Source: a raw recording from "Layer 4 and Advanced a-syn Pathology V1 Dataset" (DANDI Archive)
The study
Alpha-synuclein preformed fibrils, which seed Lewy-like aggregates, were injected into mouse primary visual cortex (V1), and neuronal calcium was imaged there in living mice months later. The collection was made to follow activity in layer 4 and at an advanced stage of pathology.

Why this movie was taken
It is one of many recordings, not chosen for its content, and may be uneventful. It shows V1 of live Scnn1a-Cre:GCaMP8s mouse 1269, 4 months after injection; whether this mouse received fibrils or was a control is not stated. The run is labelled DG, read as drifting gratings; stimulus times are not stored. Two-photon imaging shows GCaMP8s, mainly in layer 4 excitatory neurons, which brightens when they fire; aggregates are not labelled. Left: fluorescence, fixed contrast. Right: dF/F of the same field against each pixel's 30th percentile in this clip, 0% (black) to +115% (white); fine speckle is noise and embossed edges are tissue motion. Raw frames 601-1200 of 1500 (10 per second) were averaged in fours, giving 150 frames 0.4 s apart, 0 to 59.6 s, so faster changes are blurred. Frames were rigidly aligned (largest shift 5 px), smoothed and downsized. No scale; orientation may be rotated or mirrored.

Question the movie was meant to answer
Which neurons in this field change in calcium signal during the visual stimulation run, when, and how much do they do so together or separately?

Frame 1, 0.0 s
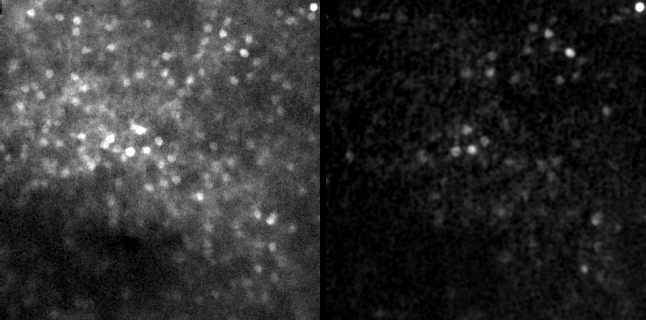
These are mainly layer 4 excitatory neurons of primary visual cortex, the main cortical targets of visual thalamus, which also excite one another and pass signals on to layer 2/3. When such a cell spikes, calcium enters through voltage-gated channels and binds GCaMP8s, so its soma brightens within a fraction of a second and fades more slowly. In mouse V1, many of these neurons prefer particular grating orientations or directions, so a drifting-grating run should recruit different subsets in turn, over shared fluctuations from locomotion and arousal. Alpha-synuclein aggregates could disturb this, but neither pathology nor treatment can be read from this field.

The clip opens a minute into the recording, with a sparse subset already active. Four neighbouring somata near the middle of the labelled band are raised together, one most strongly, while a separate strong responder and a very bright soma at the field's edge stand above their own baselines. Most other somata sit near baseline, including some with bright raw fluorescence, which probably reflects high indicator expression or resting calcium rather than current firing. The dim zone beside the band has few visible cells, perhaps because of a vessel shadow, a depth difference or weak expression. One frame cannot show whether the four cells share a stimulus preference or merely overlap by chance.

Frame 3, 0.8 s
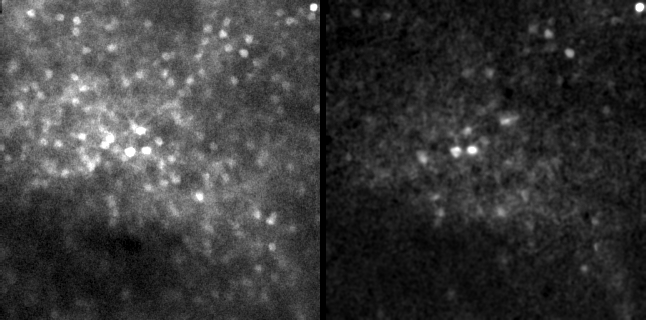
The active set is turning over within a second, and the central group of four neurons is splitting. Its two closest neighbours climb steadily, which implies continued spiking that loads calcium faster than the cells clear it. The third brightens by 0.4 s and then holds, while the fourth gains little and sinks into the rising background, so their shared elevation at the start did not reflect an equal, lasting common drive. Two more neurons join, one on either side of the group, already rising at 0.4 s and stronger at 0.8 s. Meanwhile the strong responder farther away and several cells near it decay, as expected when firing slows and calcium is pumped out.

A faint dF/F rise also spreads between the somata of the labelled band by 0.4 s and persists. This is probably neuropil, the summed calcium of dendrites, axons and out-of-focus cells, and suggests broader input to the local network. A grating onset or change could cause both, but so could arousal, and a small focus shift might contribute to the diffuse part.

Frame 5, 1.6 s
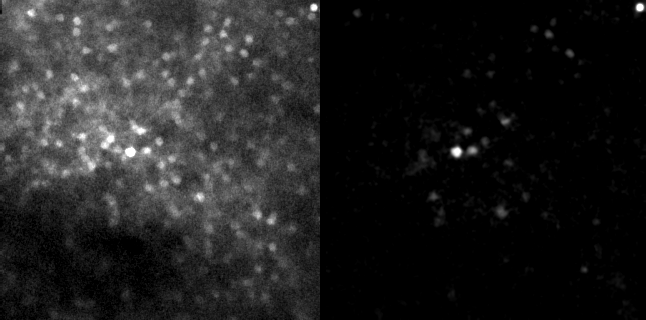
The two closest neighbours in the central group now part ways. One reaches display saturation by 1.2 s and stays there at 1.6 s, so it is probably still spiking, while its partner is already falling at 1.2 s and is much dimmer by 1.6 s, as calcium clearance overtakes entry. Adjacent layer 4 cells often differ in stimulus preference or response duration, so their shared rise need not mean a shared drive throughout. The two recruits flanking the group also fade, and the strong responder farther away keeps decaying. A cell below the group holds a modest elevation, slightly out of step with the others, and the edge soma stays bright.

The diffuse signal fades by 1.2 s, then collapses by 1.6 s, even in the cell-poor zone. Fluorescence falls by about a quarter both there and in the band, so the loss scales with tissue brightness. Stray monitor light would instead remove about the same amount everywhere, so the breadth better fits neuropil input ending across the field; in layer 2/3, neuropil activity is coherent over at least 200 µm [PMC5519560]. A shared optical change is harder to exclude. The collapse exaggerates the somatic declines, though not the pair's opposite changes.

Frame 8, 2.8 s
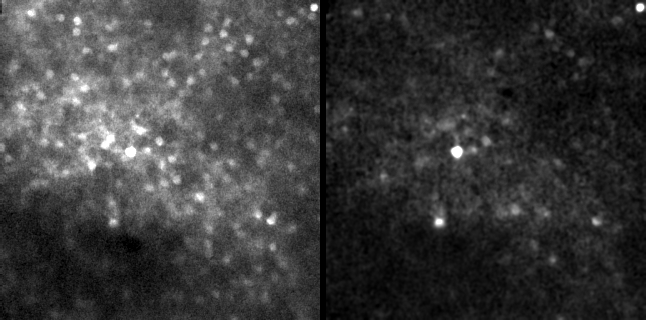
A second wave of activity is recruiting a partly new set of layer 4 neurons. After a quiet frame at 2.0 s, a soma at the margin of the dim zone rises at 2.4 s and becomes one of the strongest responders by 2.8 s. A cell in the sparser part of the band rises with it more weakly, so these two probably share a drive. The dominant central neuron strengthens again from 2.4 s, and a faint process running from its soma may be a calcium-loaded dendrite. Its close partner gains little beyond the rising background, while the next cell along brightens by 2.8 s, so neighbours still respond separately.

Diffuse signal returns too, covering much of the band by 2.4 s but sparing the upper cell cluster until 2.8 s. That uneven onset also argues against stray light and favours neuropil activity, perhaps from a new grating or arousal, though a tilted focus shift remains possible. The earlier strong responder in the late-joining area stays low.

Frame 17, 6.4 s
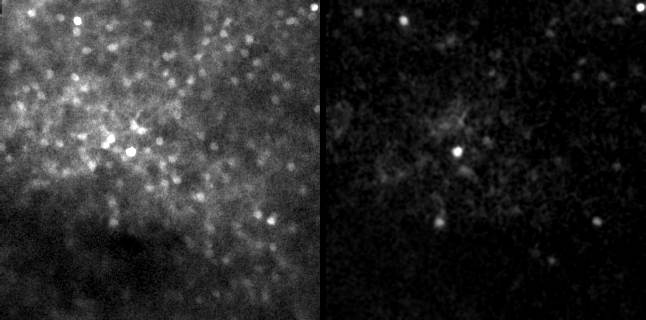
The layer 4 population keeps passing activity between subsets, and the strongest cells overlap but follow separate courses. The dominant central neuron dims through 4.8 s, as clearance outpaces calcium entry, then brightens again by 5.6 s and stays high at 6.4 s, so it has probably resumed spiking. A neuron in the upper band, only weakly raised at 3.2 s, saturates the display by 3.6 s. It dips near 5.2 s and recovers by 6.0 s, which favours renewed or continued firing over the slow decay of one burst.

The soma at the dim-zone margin decays while its supposed partner in the sparser band climbs to about 4.8 s, then weakens by 6.4 s. Their divergence weakens my shared-drive reading. A few cells rise briefly near 4.0 s, and a small upper cluster by 4.8 s, perhaps different stimulus preferences.

By 6.4 s the diffuse signal has dropped across most of the field, including the cell-poor zone, but a patch with fine, process-like strands persists above the dominant neuron. This patch probably reflects active dendrites or axons, whereas the field-wide drop could still include an optical change.

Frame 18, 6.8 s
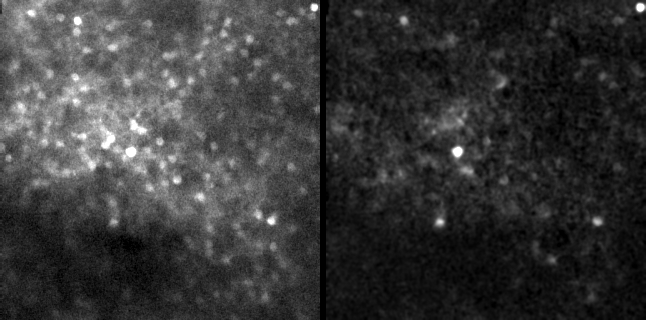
The local network's diffuse signal rebounds within 0.4 s, while individual layer 4 neurons still go their own ways. The neuron in the upper band loses some of its signal even as the background around it rises, so its firing has probably slowed or stopped and calcium clearance now dominates. The dominant central neuron stays very bright, which suggests continued spiking, though its display is near saturation. The elongated structure just below it brightens, as does the process-rich patch above, consistent with renewed activity in nearby dendrites, axons or partly focused cells. The somata at the dim-zone margin and in the sparser band also strengthen, each by more than the tissue around it, so both probably gain new spikes.

The diffuse rise looks strongest within the labelled band only because dF/F is damped where baseline is dim. Fluorescence actually grows by a similar fraction, about 12–14%, in the band and the cell-poor zone. That fits neuropil drive shared across the field, from a grating or arousal, better than a uniform light offset. However, a crescent beside a dark spot appears at one cell's edge, and such paired edges point to slight tissue movement. The small increases elsewhere therefore cannot all be counted as newly recruited neurons.

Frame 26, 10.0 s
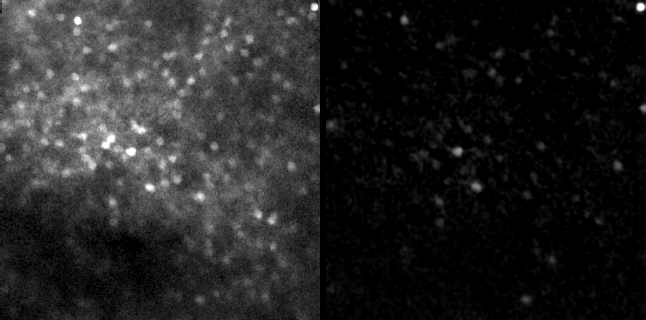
Layer 4 activity passes to another subset as the earlier responders fall silent. The dominant central neuron stays near display saturation through 8.4 s, then dims steadily from 8.8 s, so its firing has probably slowed enough for calcium clearance to win. The somata at the dim-zone margin and in the sparser band also fade, and the process-rich patch is largely gone by 8.4 s.

Recruitment is staggered: an upper-band neuron peaks near 7.6 s, and two cells beside the dominant neuron rise briefly near 8.0 s. A soma at the field's edge peaks at 8.8 s, and by 9.6 s a neuron below the dominant cell turns on, along with weaker cells farther out. Different stimulus preferences could produce this sequence, but stimulus times are missing.

Diffuse signal collapses between 9.6 and 10.0 s, even in the cell-poor zone, while somata stay sharp, which argues against a large focus shift. The loss is again a similar fraction in bright and dim tissue, roughly a tenth, so neuropil input dropping across the field explains it better than stray light. The last somatic declines are probably exaggerated by it.

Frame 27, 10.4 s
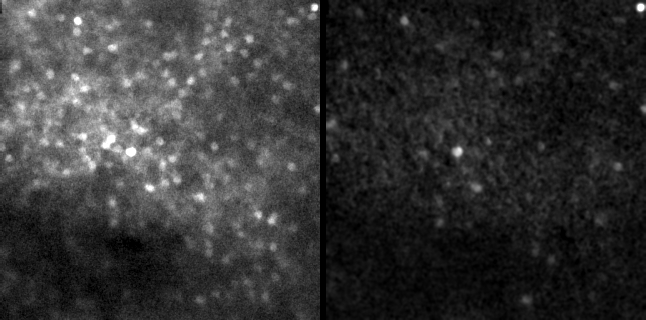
The dominant central neuron has probably resumed spiking: within 0.4 s it reverses its decline and brightens more than the tissue around it. The recently recruited neuron below it does not share this drive. It dims slightly despite the rising background, so calcium clearance now exceeds entry there, and a more isolated responder in the sparser band gains less than its surroundings. Most of the weak responders seen at 10.0 s sink into the background, which suggests that no broad new set of cell bodies has joined.

Diffuse signal returns across the labelled band and, by a similar fraction of about 13–16%, in the cell-poor zone, where the dF/F display damps it. A uniform stray-light offset should produce the larger fractional change where baseline is dim, so this pattern counts against that explanation and favours activity in dendrites and axons. The earlier drops near 2, 6.4 and 10 s hint at a roughly 4 s rhythm, perhaps grating-related, but stimulus times are needed to test that.

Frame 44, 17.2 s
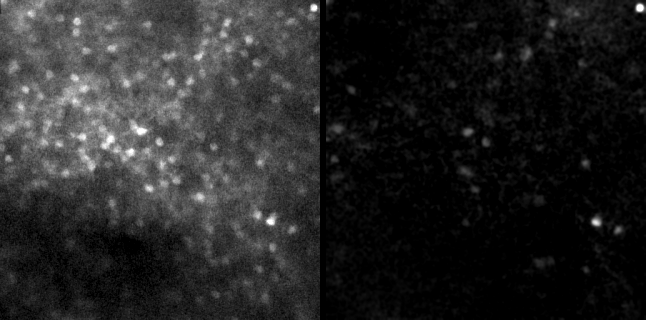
Layer 4 activity moves away from the long-dominant central neuron to a scattered set of cells with staggered timing. That neuron peaks again near 10.8 s, then fades and is lost in the background by 16.0 s, so its resumed spiking was brief and calcium clearance then won. A close neighbour, the fourth cell of the opening central group, instead peaks near 12.4 s, dips, and peaks again near 16.0 s. The first peak comes during a brief dip in diffuse signal and only the second with a rise, so its repeated recruitment does not depend on the broad input.

A neuron in the upper cluster flares at 13.6 s. By 14.8 s two left-margin somata and the neuron below the dominant cell are active, the latter for a second time; one margin soma peaks again at 16.0 s, and all three are much weaker by 17.2 s. In the sparser band, one neuron is up by 12.8 s, while its neighbour rises from 14.8 s, saturates by 15.6 s and stays bright, so even this pair starts separately.

Diffuse signal weakens around 13.6–14.8 s, recovers at 16.0 s and collapses by 17.2 s, which fits my proposed 4 s rhythm, though with shallower dips than before.

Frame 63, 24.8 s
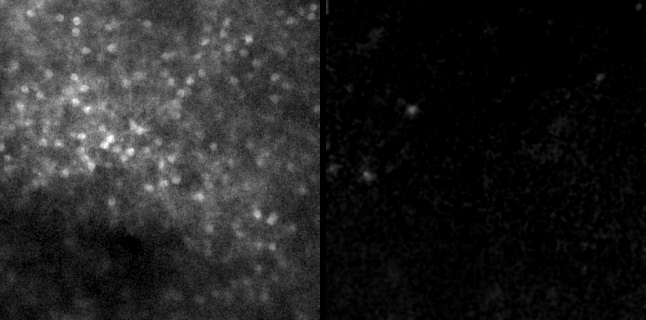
The layer 4 network drops out of a sustained active state. Roughly 20 somata stood clearly above their surroundings at 16.8 s, but only about five do by 20 s, and one to five in most later frames. Static structure stays sharp, so lost focus does not explain it; arousal or the stimulus could have changed. The sparser-band pair that dominated at 17.2 s decays and is gone by 23.6 s, as calcium clearance overtakes entry. The very bright edge soma, raised since the start, falls from about 19 s in raw fluorescence too. It has lost about half its signal by 22 s and nearly all by 24.8 s, so its long activity has probably ended.

A neuron below the pair turns on at 18.8 s, with a brief diffuse rebound, then stays raised through the next trough at 19.6 s, so the broad signal does not set its duration. A left-margin soma also re-brightens at 18.8 s, beside another weakly active one.

Diffuse signal rebounds at 20.4 s, collapses again at 21.6 s, about 4 s after the last collapse, and rebuilds to 23.6 s. A sparser-band soma rises briefly near 22.4 s, while one upper-band neuron peaks near 22.8 s and is still up at 24.8 s, joined by a cell nearer the dim zone. By then the diffuse signal has withdrawn mainly from the upper field. That unevenness favours local neuropil, or tilted focus, over uniform stray light.

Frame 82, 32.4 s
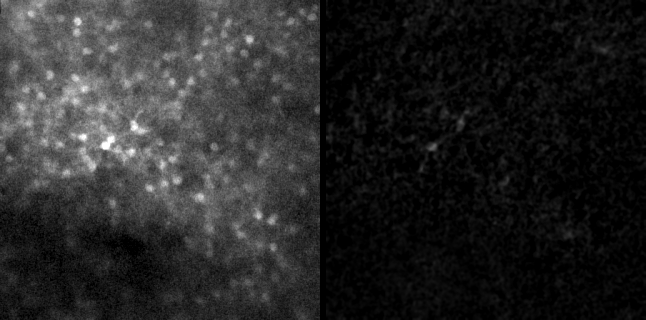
The layer 4 network goes through two near-silent spells, then recruits a brief, scattered group of neurons. The upper-band neuron and the cell nearer the dim zone lose nearly all their signal by 26.0 s, as clearance overtakes calcium entry, leaving a left-side soma faintly raised. Diffuse signal returns by 27.2 s with few distinct somata. A blurred patch in the sparser band at 28.8 s is probably local neuropil or an out-of-focus cell.

After a second collapse, which begins near 29.6 s and is deepest at 30.4 s, one central-group neuron and an isolated sparser-band soma stand out at 31.2 s among several weaker cells, so they may share a drive. By 32.4 s most have faded; the central neuron stays weakly raised, along a thin strand toward a neighbour. This is probably a calcium-filled process, though several somata also lose clarity, so a focus shift could have exposed it.

The field-wide collapses about 4 s apart strengthen the proposed rhythm. Their size scales with tissue brightness, so visually driven neuropil is a better source than a uniform leak of monitor light. They still exaggerate the somatic drops.

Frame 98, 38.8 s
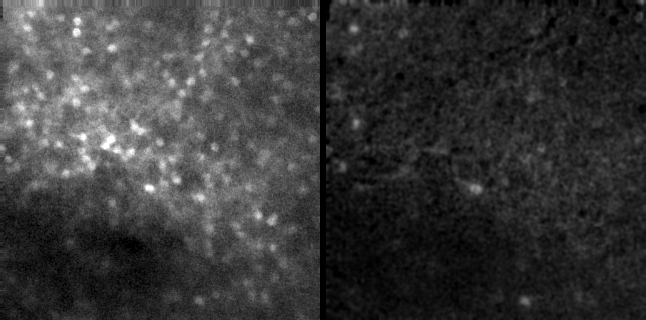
The layer 4 network falls almost silent, then recruits small groups in sequence. At 33.6 and 34.4 s nearly every soma and the neuropil sit at or below baseline, but one neuron below the central group, which had brightened at 32.8 s, stays faintly raised. It strengthens again to a peak near 36.4 s, so its drive is at least partly independent of the diffuse signal. The neuron at the far end of the earlier strand is also active at 35.6–36.8 s, while its partner is not, so the apparent link need not mean shared firing.

From 37.6 s both fade and left-margin somata light up, while hazy upper-band patches and a ring-shaped soma, its nucleus probably free of indicator, rise with the neuropil. At 38.8 s a neighbour of the first cell, nearer the dim zone, turns on within one frame as the margin somata stay raised.

The tissue also shifts at 38.8 s, by a few pixels, probably because the mouse moved. Arousal could raise the neuropil, but a changed focal plane may account for the strands. A soma low in the sparser field that stands out now was also active near 10 s, so it is not newly exposed by the shift.

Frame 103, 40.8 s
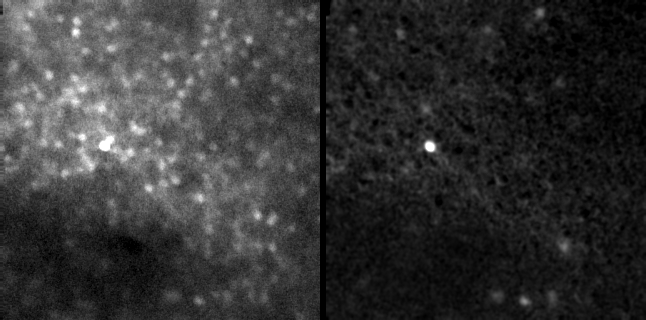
One central layer 4 neuron, the one that fired briefly near 31.2 s, now fires strongly while the other central cells stay quiet. Near baseline at 39.2 s, its soma is intensely bright by 39.6 s and saturates the dF/F display from 40.0 s through 40.8 s. The rapid onset implies a burst, and the plateau probably reflects continued spiking. Adjacent somata and neuropil do not rise comparably, so shared background input or an optical offset cannot explain it. It may be receiving drive that matches its preferences.

The neuron nearer the dim zone fades as this cell turns on, but that handover need not mean inhibition between them. A sparser-band cell and a small cluster beyond it are also up by 39.6–40.0 s, more weakly, with a time course close to the central neuron's, so they may share some drive.

Tissue motion peaks around 39.2 s, then largely settles. The strands vanish, supporting a focus change, but the low soma that stood out as the tissue moved stays active and gains active neighbours, so calcium activity is the better explanation for it.

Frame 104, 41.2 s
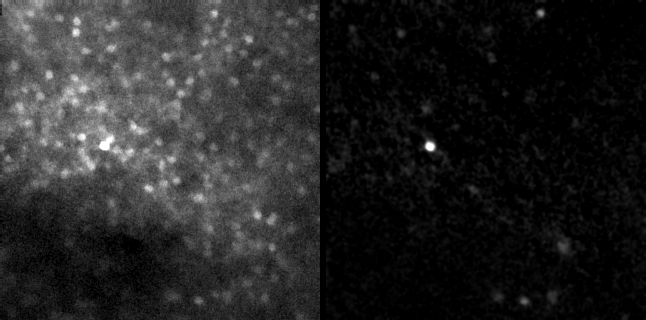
The central neuron keeps a high calcium load while the diffuse signal around it collapses within 0.4 s, so its activity is largely independent of whatever drives that background. Its soma stays near display saturation, which fits continued spiking or slow calcium clearance after the burst and would hide a modest decline. The small cluster beyond the sparser band, the sparser-band cell and a soma near the upper edge also remain above baseline. No strong new responder appears, and the faint cells that now seem clearer were probably already raised and veiled by haze.

The raw fluorescence darkens too, even in the cell-poor zone, while somata stay sharp, which argues against a large focus shift. The loss is a similar fraction everywhere, about 12–17%, so neuropil input ending across the field fits better than lost monitor light, which would remove equal amounts. Signal below baseline displays as black, which hides the rest of the fall. This collapse comes at the same point of a 4 s cycle as those near 1.6, 17.2, 21.6, 25.6, 29.6 and 33.6 s, which supports the rhythm.

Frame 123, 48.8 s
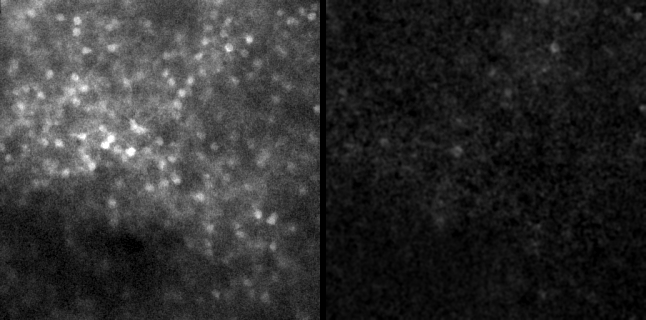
The dominant central neuron stops firing strongly, and the layer 4 network goes quiet before a weaker, staggered set of cells takes over. Its soma is still near saturation at 42.4 s, when nearly all the surrounding tissue is below baseline, then falls by half within about 1 s and is barely raised by 46.4 s. GCaMP8s fading this quickly makes sustained spiking a better explanation for the earlier plateau than slow calcium clearance. The small cluster beyond the sparser band also fades by 44.8 s, so those cells may have shared part of the drive.

A neuron in the upper band rises at 43.6 s, fades, and peaks again at 47.6 s, alongside a soma in the sparser band. By 48.8 s both have weakened, while a different upper-band cell rises modestly and the central neuron that led the first 10 s is weakly raised again.

Diffuse signal stays low through the lull and returns by 47.6 s, so network input may be recovering, though focus could contribute. The dips at 42.8 and 46.0 s still fall near the expected phase, so the lull makes the 4 s rhythm shallower without breaking its timing.

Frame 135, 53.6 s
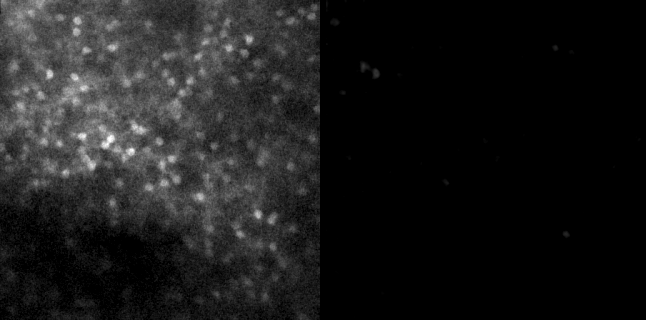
The layer 4 network recruits a new small group of neurons between two near-silent moments. The upper-band neuron peaks at 49.2 s, with two left-margin somata close behind, then all fade, and by 51.2 s almost no soma stands above baseline. At 52.0 s diffuse signal returns, and a left-side soma, a margin neighbour and a cell near the dim zone rise together, so they may share a drive. A sparser-band soma climbs with them but peaks one frame later, at 52.4 s, so its timing separates it only slightly.

By 53.6 s the margin soma and the cell near the dim zone have nearly faded. The left-side soma still shows, now beside a close neighbour that was only hazy before, and the sparser-band cell remains faintly raised. These survivors probably carry real calcium loads, because tissue around them, even the cell-poor zone, falls below baseline and its raw fluorescence darkens. The fall is about 27% in both band and cell-poor zone, which fits neuropil input ending rather than lost stray light, and exaggerates the somatic declines. The smaller dip at 51.2 s came only about 2.4 s before this one, so a half-cycle dip may sit inside the 4 s rhythm.

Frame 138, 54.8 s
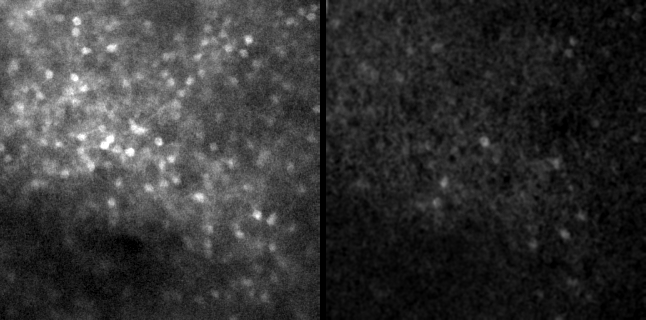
Layer 4 activity moves from the left-side pair to a central neuron and a few cells toward the dim zone, while broader network signal returns. The central neuron is not new: it is the fourth cell of the opening group, which also peaked near 12.4 and 16.0 s. It turns on at 54.0 s, when nearly everything around it is still below baseline, and is strong by 54.4–54.8 s. Its spiking therefore began before the diffuse rise and cannot be explained by it. The left-side pair barely stands above the haze by 54.8 s as the background climbs, so it has gained little of the new drive. Two somata bordering the dim zone strengthen through 54.8 s, one of them already active at 52.0 s, with several sparser-band cells raised more weakly, so they may share part of a later drive.

Diffuse signal builds from 54.4 s. It looks weak in the cell-poor zone because dF/F is damped there, but between 54.4 and 54.8 s fluorescence grows by about 13% in both zone and band, as neuropil input shared across the field would produce. The rise is smaller in the sparser band, so it is not one uniform gain change. The field shifts by less than a pixel, too little to show that the mouse moved, so locomotion or arousal cannot be read from it.

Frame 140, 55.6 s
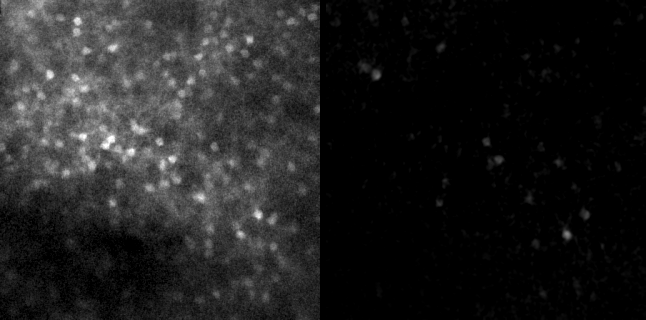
Layer 4 activity passes to several separate neurons just as the broad network signal collapses. The sparser-band soma that was modestly raised at 54.8 s, and had led near 52.4 s, brightens through 55.6 s. Faint strands beside it may be calcium-filled dendrites, and a nearby soma joins by 55.6 s. Next to the fading central neuron, a close neighbour stands out at 55.2 s, so even adjacent cells peak in turn. The left-side pair also re-emerges, one cell most clearly. Much of that is the haze lifting, though this cell also rises slightly, so its apparent loss at 54.8 s was largely masking. The sparser-band rise opposes the falling background, so network-wide input cannot explain it. Meanwhile, both dim-zone border somata decay, as calcium clearance overtakes entry.

The diffuse signal weakens by 55.2 s and is gone by 55.6 s, even in the cell-poor zone, where it falls by the same fraction as in the band, about a fifth. Neuropil input has probably ended, with stray light unlikely, though a focus change could contribute. This dip comes 2 s after the last collapse, as a half-cycle within a 4 s rhythm would.

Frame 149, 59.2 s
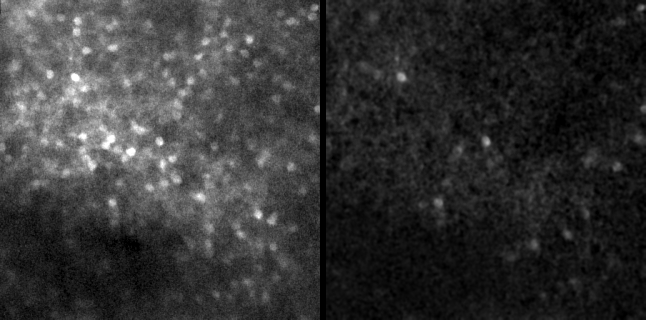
Layer 4 activity passes to new neurons while broad network signal drops and recovers around them. The 55.6 s responders, including the left-side pair and the sparser-band soma, mostly weaken by 56.0 s. At 56.4 s the central neuron that led the first 10 s brightens briefly. A neighbour of the pair and a soma at the dim-zone border then brighten strongly by 56.8 s. Both stay raised when nearly all other tissue falls below baseline at 57.6 s, so they probably carry real calcium loads. The border soma is faint by 58.4 s and recovers by 59.2 s, as the neighbour also climbs back, so these two may share a drive. The central neuron that fired near 54.4 s climbs again from 58.0 s, probably through renewed spiking. The edge soma that was bright for the first 20 s also reappears by 59.2 s, so its earlier silence was not permanent.

Diffuse signal returns first in the upper-left tissue at 58.4 s, then across the field, an uneven onset that favours neuropil over uniform stray light. Collapses near 53.6 and 57.6 s are 4 s apart, with a smaller dip at 55.6 s, so a 4 s rhythm with a half-cycle dip describes them. Stimulus times are still needed to tie it to gratings.

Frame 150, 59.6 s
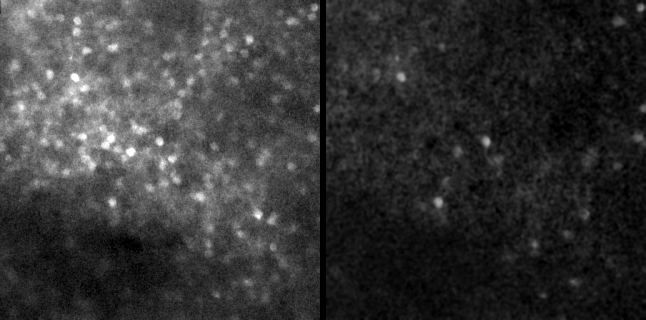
The border neuron beside the dim zone has probably fired again: within 0.4 s its soma brightens in both raw fluorescence and dF/F, drawing level with the neighbour of the left-side pair, which holds its level. The central neuron also stays bright, so calcium entry there still at least matches clearance. A thin strand now runs from its soma toward a weakly raised cell. This is probably a calcium-filled process, though a small focus change could expose it and it does not show a connection. An isolated sparser-band soma and another nearer the dim zone fade. At the field's margin, the edge soma that was bright for the first 20 s keeps rising, to about half of full display, so it can be recruited again.

The diffuse signal changes little, so it cannot explain the border neuron's jump. The clip thus ends with a few layer 4 neurons active, mostly with separate timing, over a shared background that rises and falls about every 4 s. That regularity favours a stimulus-paced background over arousal alone, but without stimulus times no cell's firing can be assigned to a grating, and nothing here bears on pathology.

